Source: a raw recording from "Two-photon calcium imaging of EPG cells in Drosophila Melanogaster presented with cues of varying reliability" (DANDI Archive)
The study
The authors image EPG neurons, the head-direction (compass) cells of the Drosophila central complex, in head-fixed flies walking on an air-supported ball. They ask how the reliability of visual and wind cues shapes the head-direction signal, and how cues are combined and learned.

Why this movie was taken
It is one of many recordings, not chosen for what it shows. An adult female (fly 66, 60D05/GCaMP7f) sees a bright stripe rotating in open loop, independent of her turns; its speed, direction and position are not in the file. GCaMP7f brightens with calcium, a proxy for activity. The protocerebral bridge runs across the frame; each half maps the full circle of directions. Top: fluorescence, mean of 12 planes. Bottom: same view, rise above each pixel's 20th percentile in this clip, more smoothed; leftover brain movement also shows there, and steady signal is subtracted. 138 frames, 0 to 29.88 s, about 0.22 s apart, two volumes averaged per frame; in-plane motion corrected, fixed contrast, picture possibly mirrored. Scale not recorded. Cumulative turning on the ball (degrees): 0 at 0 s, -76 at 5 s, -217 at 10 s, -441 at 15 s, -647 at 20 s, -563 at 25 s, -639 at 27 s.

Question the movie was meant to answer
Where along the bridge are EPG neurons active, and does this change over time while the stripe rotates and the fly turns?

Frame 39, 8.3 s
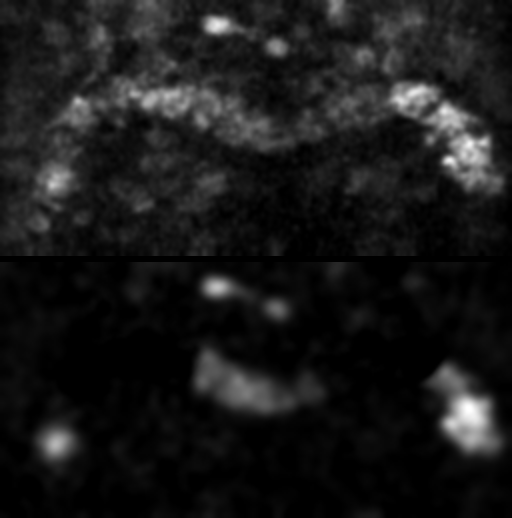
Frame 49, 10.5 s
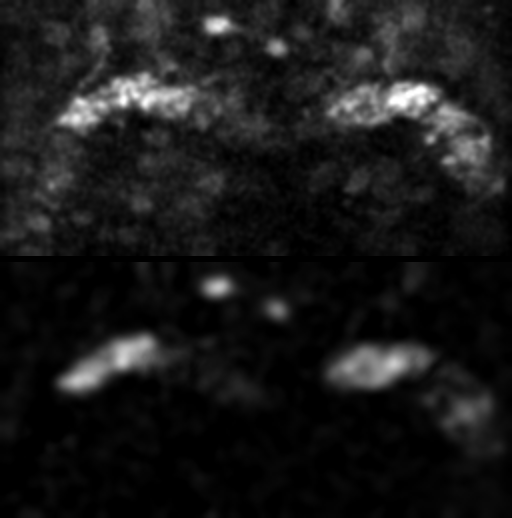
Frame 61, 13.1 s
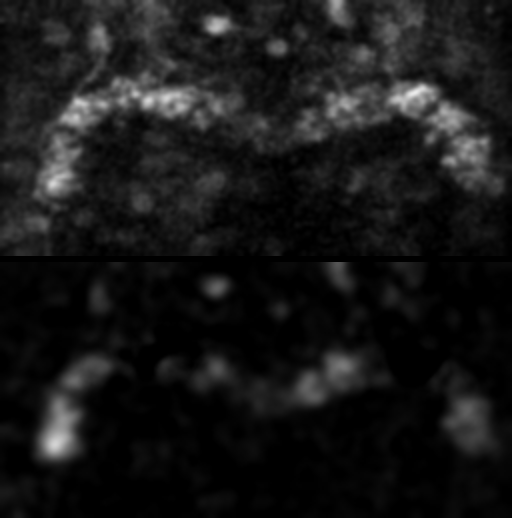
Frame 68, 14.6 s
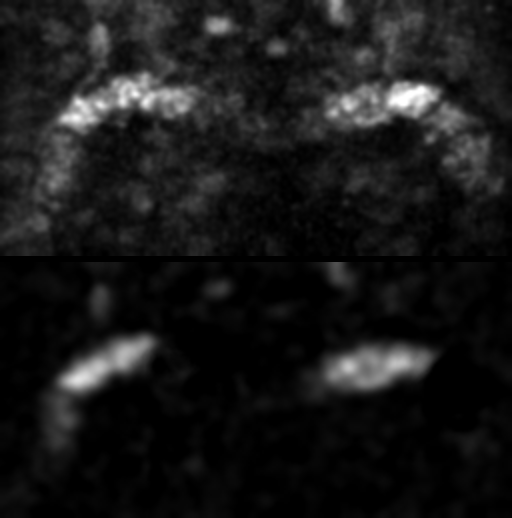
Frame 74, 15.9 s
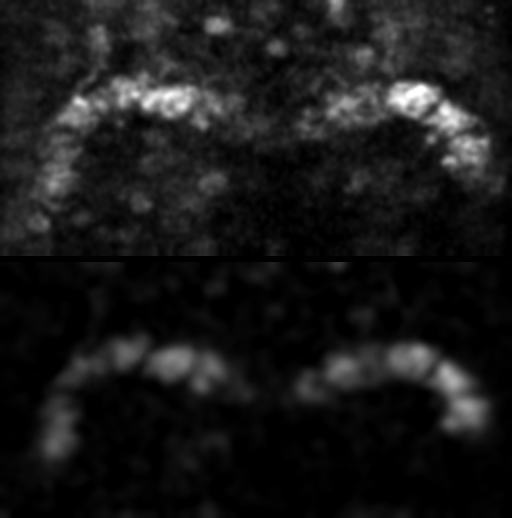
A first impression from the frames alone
A weak second peak stays at a fixed site for about four seconds while the main bump shifts and weakens. Seen in frames: from 10.5 to 14.4 s the outer right stays moderately active at nearly the same place while the main activity goes from outer left and right inner-to-shoulder to far outer left and inner right, then back. At about 13.5 s the second peak briefly leads on the right, and by 14.6 s it is gone. The notes call it first a remnant, then sustained drive, then a leading edge. A fixed location fits a leading edge poorly, and four seconds is long for indicator decay. Established: a ring attractor with broad inhibition should normally suppress a second peak. Inference: one peak might carry the visual estimate and the other the self-motion estimate, or this may be a wide bump with a trough.

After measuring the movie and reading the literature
Second compass peak is mostly a baseline effect
A faint second spot of activity that seemed to sit still for four seconds in a fly's compass is mostly created by how the background was subtracted; beneath it is a weak, broad activity pattern that only briefly looks two-peaked.

What cannot be tested comes first. Whether either peak follows the stripe needs the stripe's position, which is not in the file; whether brief two-lobed frames are a smeared jump needs the unaveraged volumes. The visual-versus-self-motion idea is therefore untested, and the evidence for a lasting second peak is weak.

The compass neurons normally form one bump, seen once in each half of the bridge. In the baseline-subtracted panel a second, weaker spot does appear at the outer right, with a counterpart near the left midline, over frames 49-67. It is not in-plane drift, saturation or repeated frames.

It looks separate because of a dark gap, and that gap comes largely from excerpting. The 20th percentile was taken from one 30 s clip in which the middle glomeruli were rarely quiet, so part of their activity was subtracted. The same fly was filmed in the same field in rec_15982095 with the bump mostly elsewhere, which supplies an independent floor: 301 instead of 629 units for glomerulus R5, 258 instead of 501 for L4. With that floor, the gap is present in both halves in 3 of 19 frames, against 10 of 19 in the displayed subtraction. Matching brightness at equal bump states shows nearly uniform gain (1.05-1.13) and leaves 2 of 19. One synthetic bump put through the same subtraction yields a similar average second spot.

Several results go the other way. Fitted profiles keep two maxima in 9 of 19 frames after pooling. Synthetic single bumps give none under the displayed subtraction, while real data give 14. Pooling worsens one-peak fits at frames 62-64, and a cruder gain correction leaves the gap in 8 of 19. So baseline subtraction explains the steady gap, not everything.

What is left is real but modest. The bump is weak and broad, and the outer right keeps 0.3-0.5 of its range, though a similar sector cleared in about three frames after another departure, so this is not leftover indicator. At frames 50 and 62-64 both halves agree on two lobes, but the second lobe's position changes from about 0 to 108 and then 84-273 degrees. It is not one fixed peak. Brief two-maximum frames also occur in this fly's other movie (7 of 138). All counts come from one fly.

The nearest paper I opened, PMC12321575, relates bump width to cue reliability and discards poor one-peak fits; the passages found do not mention a second peak, and its figures were not visible. Modelled bumps can jump abruptly (PMC7419142). The fixed four-second second peak is best read as a baseline artefact over a weak, broad bump; the sub-second two-lobed frames are an unresolved minor lead.

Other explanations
1. Two competing heading estimates (visual and self-motion): about 10%. For: frames 50-52 and 62-63 have roughly opposed lobes, with halves agreeing at 50 and 62-64. Against: second-peak phase is not fixed and the dip is in 2-3 of 19 frames. The decisive test (second peak against learned stripe offset) cannot be run: no stripe position.

2. Time smear of a fast-moving or jumping bump: about 12%, overlapping the preferred reading. Each frame averages two volumes and the indicator is slow; stripe speeds in Methods are 30-200 deg/s. It could make the raised floor and the brief two-lobed frames. Needs the unaveraged volumes; not available here.

3. Leftover indicator from the earlier bump: about 3% as the whole story. Against: a similar sector elsewhere cleared in about 3 frames, here it persisted and rose again. May contribute in frames 48-50.

4. Brain movement or focus change: unlikely. In-plane shift 0.2 px or less; both halves change together. Axial movement not measurable in a 12-plane mean.

5. Gain differs between the two movies, making the pooled floor wrong: unlikely, since gain at matched bump states is 1.05-1.13 and deep tissue medians match (103 and 102; 215 and 190). Against that, one cell-body region changed from 783 to 513.

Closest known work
Nearest opened: PMC12321575 (passages). Same dataset; reports wider, lower bumps when cues are less reliable and discards poor one-peak fits. Different: does not, in the passages found, describe a second peak. Left as new: only the unresolved brief two-lobed frames.

PMC7419142 (opened, passages): model in which the fly bump can jump abruptly because inhibition is global. Same: abrupt transfer. Different: model only; no coexisting peaks in the passages read.

PMC5440168 (opened, passages): EPG imaging in the bridge, one bump per half, lowest-10% baseline. Same preparation; no second peak within a half in the passages read.

PMC11349202 (opened, no match for two bumps or jumps). PMC9584540 (not opened, abstract only): theory of multi-bump ring attractors. PMC4704792 could not be opened.

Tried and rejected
First left-right phase assignment was 45 deg off; replaced in a check, and a data-driven phase gave similar R2 values. One- versus two-peak information criterion was dropped: two peaks win in 110 of 138 and 99 of 138 frames, so it does not discriminate; it also favoured two peaks in more window frames with pooled range (14 of 20) than clip baseline (11 of 20). Fitted-peak prominence is also sensitive to fit shape, so a fit-free dip count was added. The 98th-percentile gain correction was replaced by matched-state gain. Rotation spectra gave no single stripe speed. In fly 62 few pixels had an inflated clip baseline (1% and 8%, against 17% and 19% in fly 66), so the problem is not general.

